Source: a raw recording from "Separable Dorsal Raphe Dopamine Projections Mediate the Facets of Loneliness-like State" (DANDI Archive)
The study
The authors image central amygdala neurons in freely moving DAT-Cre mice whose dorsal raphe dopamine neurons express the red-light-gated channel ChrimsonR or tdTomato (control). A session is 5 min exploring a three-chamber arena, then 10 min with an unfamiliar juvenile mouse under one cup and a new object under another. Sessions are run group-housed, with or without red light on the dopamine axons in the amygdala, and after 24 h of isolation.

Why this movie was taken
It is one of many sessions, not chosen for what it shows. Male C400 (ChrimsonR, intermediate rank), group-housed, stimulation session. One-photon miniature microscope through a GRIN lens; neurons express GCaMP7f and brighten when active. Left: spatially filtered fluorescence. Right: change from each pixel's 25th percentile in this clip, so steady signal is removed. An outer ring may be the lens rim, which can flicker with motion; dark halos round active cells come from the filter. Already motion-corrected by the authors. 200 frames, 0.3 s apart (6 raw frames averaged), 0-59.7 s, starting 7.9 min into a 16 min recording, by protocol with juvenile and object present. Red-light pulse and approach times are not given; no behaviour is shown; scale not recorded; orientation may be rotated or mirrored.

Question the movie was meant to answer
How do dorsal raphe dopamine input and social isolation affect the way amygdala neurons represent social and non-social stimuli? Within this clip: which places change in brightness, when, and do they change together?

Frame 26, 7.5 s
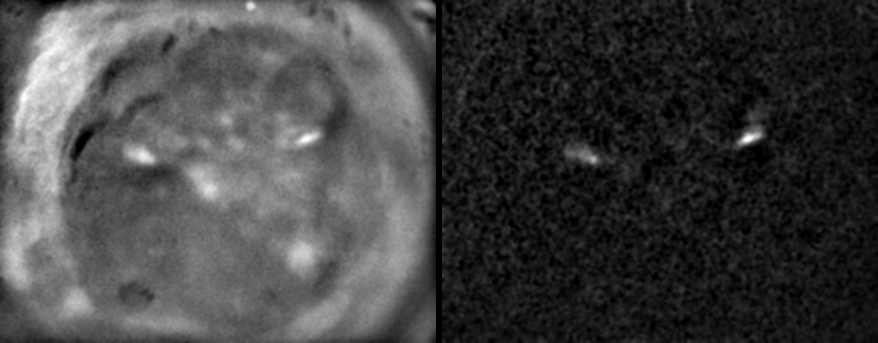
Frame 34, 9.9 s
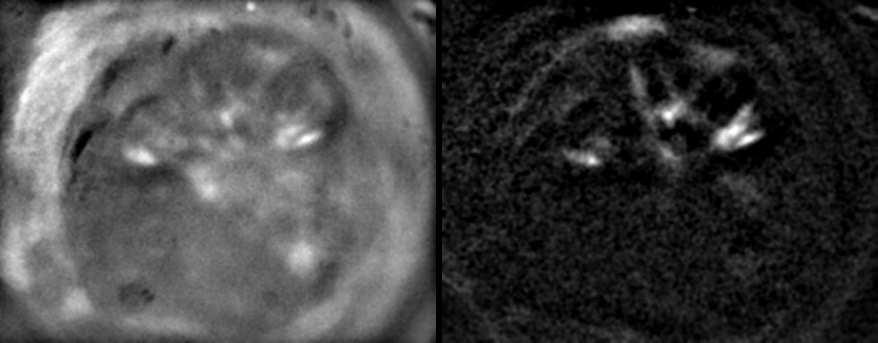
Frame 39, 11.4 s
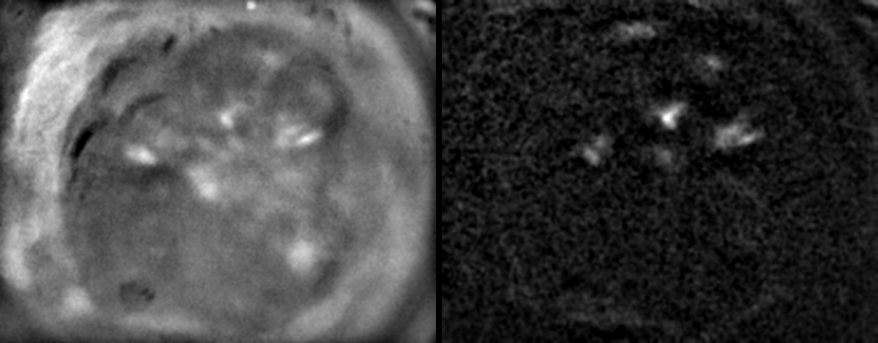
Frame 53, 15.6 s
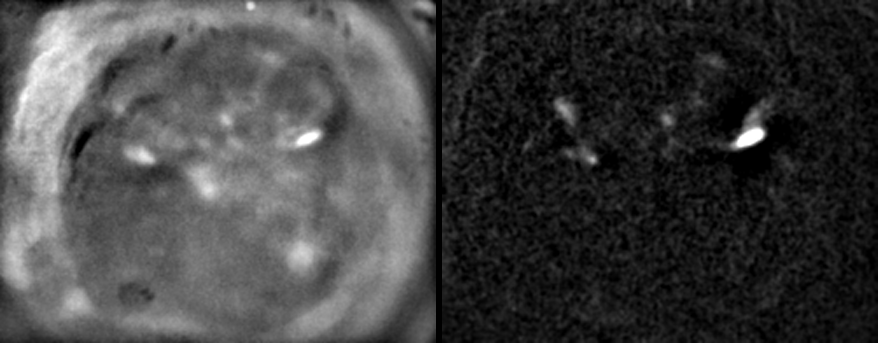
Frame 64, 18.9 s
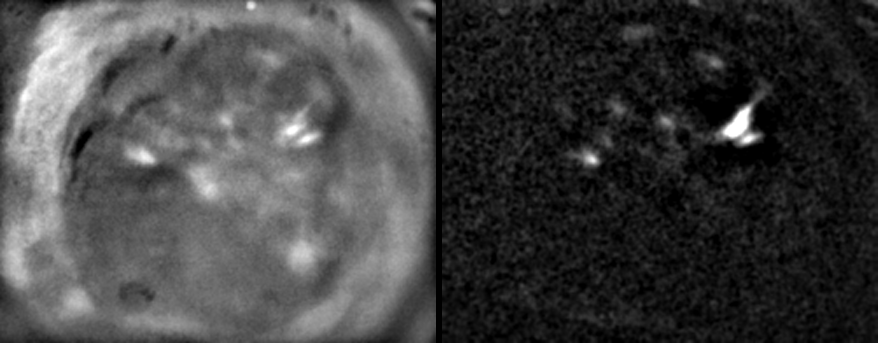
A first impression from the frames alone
The left neuron bursts in two modes: with a fixed set of companions, or almost alone. Seen: near 9.9, 20.7 and 52.5-54 s the left neuron is active with the upper neighbour, the streak and the rim patch. At 18.6 s the upper neighbour and rim patch appear weakly with it. At 12.9-13.5, 26.4-27.0 and 58.8 s it is equally or more conspicuous while the upper neighbour and streak are dark. The right pair and central site join the first two companion events strongly or partly, but not the 52.5 s one. Inference: the left neuron plus these companions may be a core ensemble with optional members, and the same cell may also respond to a private input. Burst size alone would then not say which input is active, which matters when classifying cells as social or object responsive.

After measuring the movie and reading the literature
Busy amygdala neuron overlaps occasional group bursts
In a one-minute clip from one mouse, a very active amygdala neuron brightened 11 times, 4 of them close to a brightening of a small group of other spots, which is only slightly more overlap than its own busyness would give.

What could not be tested comes first: recurrence over the full session, and timing against approaches and light pulses. Everything below is one mouse and one minute.

The left neuron is the busiest place measured, with eleven rises. The neighbour above it, a narrow streak and a patch at the upper lens rim brighten together at 9.6, 20.4-21 and 52.5 s, with a weak repeat near 17.4 s. Three of the eleven rises fall near a clear companion event, one near the weak one and seven near none. Its largest solo rises, at 12.3 and 58.2 s, exceed every accompanied rise while the companions do not rise. So the visible core of the observation holds. Residual shift is at most 0.6 displayed pixel and does not predict recruitment; bleed is excluded because the neighbour stays dark during a large burst.

Details change the story. At 9.9 s the neuron is bright because it fired alone 0.6 s earlier; when the companions jump it is flat or falling. It is therefore rising with them in two of three clear events. 'Alone' is relative, since other places join at 6.3, 40.5 and 58.2 s.

The companions are a real unit: onset correlations of 0.55 to 0.79 exceed every time shift and survive background subtraction and removal of any one event. The left neuron's membership is weaker. Three of three coincidences arise by chance in 4.5% of circular shifts and 7.6% of local jitters, four of four in 2% and 2.7%. Allowing for picking the best of twelve places does not change the circular values, but the companions were also chosen after looking. Against my reading, its correlation with streak and rim patch exceeds all shifts and is not broad background; yet both weaken to p about 0.03-0.04 without the 20.4 s event, and that with the neighbour vanishes. Intermediate recruitment values mean two discrete modes are not shown.

Central and top-right sites rise with the companions, and ring-shaped light accompanies two events. A broader population or out-of-focus event is my inference; the rim patch may not be a cell. One-photon mixing, 0.3 s averaging and a short excerpt could all sharpen the impression.

In five other mice the generic pattern never exceeds shuffled timing. The source passages read report no event-by-event co-activity, and red light came every second, so it does not single out these events. Neurons shared between ensembles are known in cortex, as are variable population coupling and field-wide GRIN-lens events.

Conclusion: a busy cell overlapping occasional group events, with possible weak coupling. A core ensemble plus a private input is not established.

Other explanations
1. Core ensemble containing the left neuron plus a separate private input (first reader), about 15%. For: 3/3 or 4/4 coincidence; streak and rim correlation survives background subtraction; recruitment does not grow with left-neuron rise size (Spearman -0.59, p=0.056). Against: only 3-4 events, p 0.02-0.08, coupling to the neighbour vanishes without one event, the neuron leads by 0.6 s and does not rise at 9.6 s, no behaviour or pulse times.
2. Graded population coupling without discrete modes, about 10% by itself, overlapping the best reading. Summed companion index over 11 rises: 30.1, 26.6, 14.9, 7.8, 5.6, 5.4, 4.0, 1.8, 0.7, 0.6, -0.8. Intermediate values exist, so two modes are not demonstrated; 11 points cannot exclude them.
3. Motion, focus or rim flicker, under 5% as the whole cause. Shift does not predict the companion index (rho -0.32, p=0.35). Three of four rim controls correlate with the rim patch at -0.10 to 0.16, the upper-left one 0.19. Against dismissing it: the upper-left rim control rises at companion events (p=0.011) and ring-shaped light accompanies the 9.6 and 20.4 s events, so the rim patch may be blurred out-of-focus light, not a cell.
4. Streak and rim patch are one structure: open. Near-zero lag favours it; different half-decays (streak 0.6-0.9 s, rim 0.9-2.4 s) weigh against simple duplication. It would cut the independent companions to two.
5. Light bleed from left neuron to neighbour: excluded as the cause; neighbour is 0.9 when the left neuron is 26.9 (13.2 s).
6. Red-light pulses: not supported as event timer. Methods give 8 pulses at 30 Hz every 1 s, too regular alone to pick 3-4 irregular times; not tested against pulse times.
7. Processing: averaging six frames limits timing to 0.3 s and can make near events look simultaneous; one-photon projection can mix depths; a 60 s excerpt can make 3-4 coincidences look like a rule. The percentile subtraction in the right panel is not the cause: left-panel traces show the same.

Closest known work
Nearest: PMC8376248 (passages opened), mouse visual cortex, two-photon: ensembles with core cells, and under 20% of neurons in more than one ensemble. Same: a cell can join different groups. Differs: cortex, many events, statistical ensembles. What is left as new here is only a one-cell, one-minute possible example in central amygdala.
PMC6450901 (passages opened): motor cortex neurons differ in population coupling (soloists, choristers), and coupling is tunable. Same idea of joining or not joining; differs in comparing cells, not bursts of one cell.
PMC6338468 (passages opened): striatal cholinergic interneurons through a GRIN lens; field-wide neuropil bursts with somata superimposed. Same: widespread one-photon events mixed with somatic signals. Differs: region and cell type; neuropil leads soma, whereas here the left neuron can lead.
PMC11723578 (keyword search only): single-cell imaging of central amygdala in conditioning; the co-activity terms searched matched only its reference list.
PMC13171287 (abstract only): soloists and choristers as ends of a continuum.
PMC12316461: source, opened.

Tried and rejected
Two automatic detectors: the first missed the left neuron, the second did not flag it as two-mode; zeros discarded in favour of a check. Image shift as cause rejected. Bleed into the neighbour rejected. Recruitment growing with burst size rejected (trend is the reverse). Broad background as the source of the left neuron-streak and -rim correlation rejected (unchanged after local subtraction); this went against my reading. Robust left neuron-neighbour coupling rejected (gone without the 20.4 s event). Other-movie replication not above shuffle.

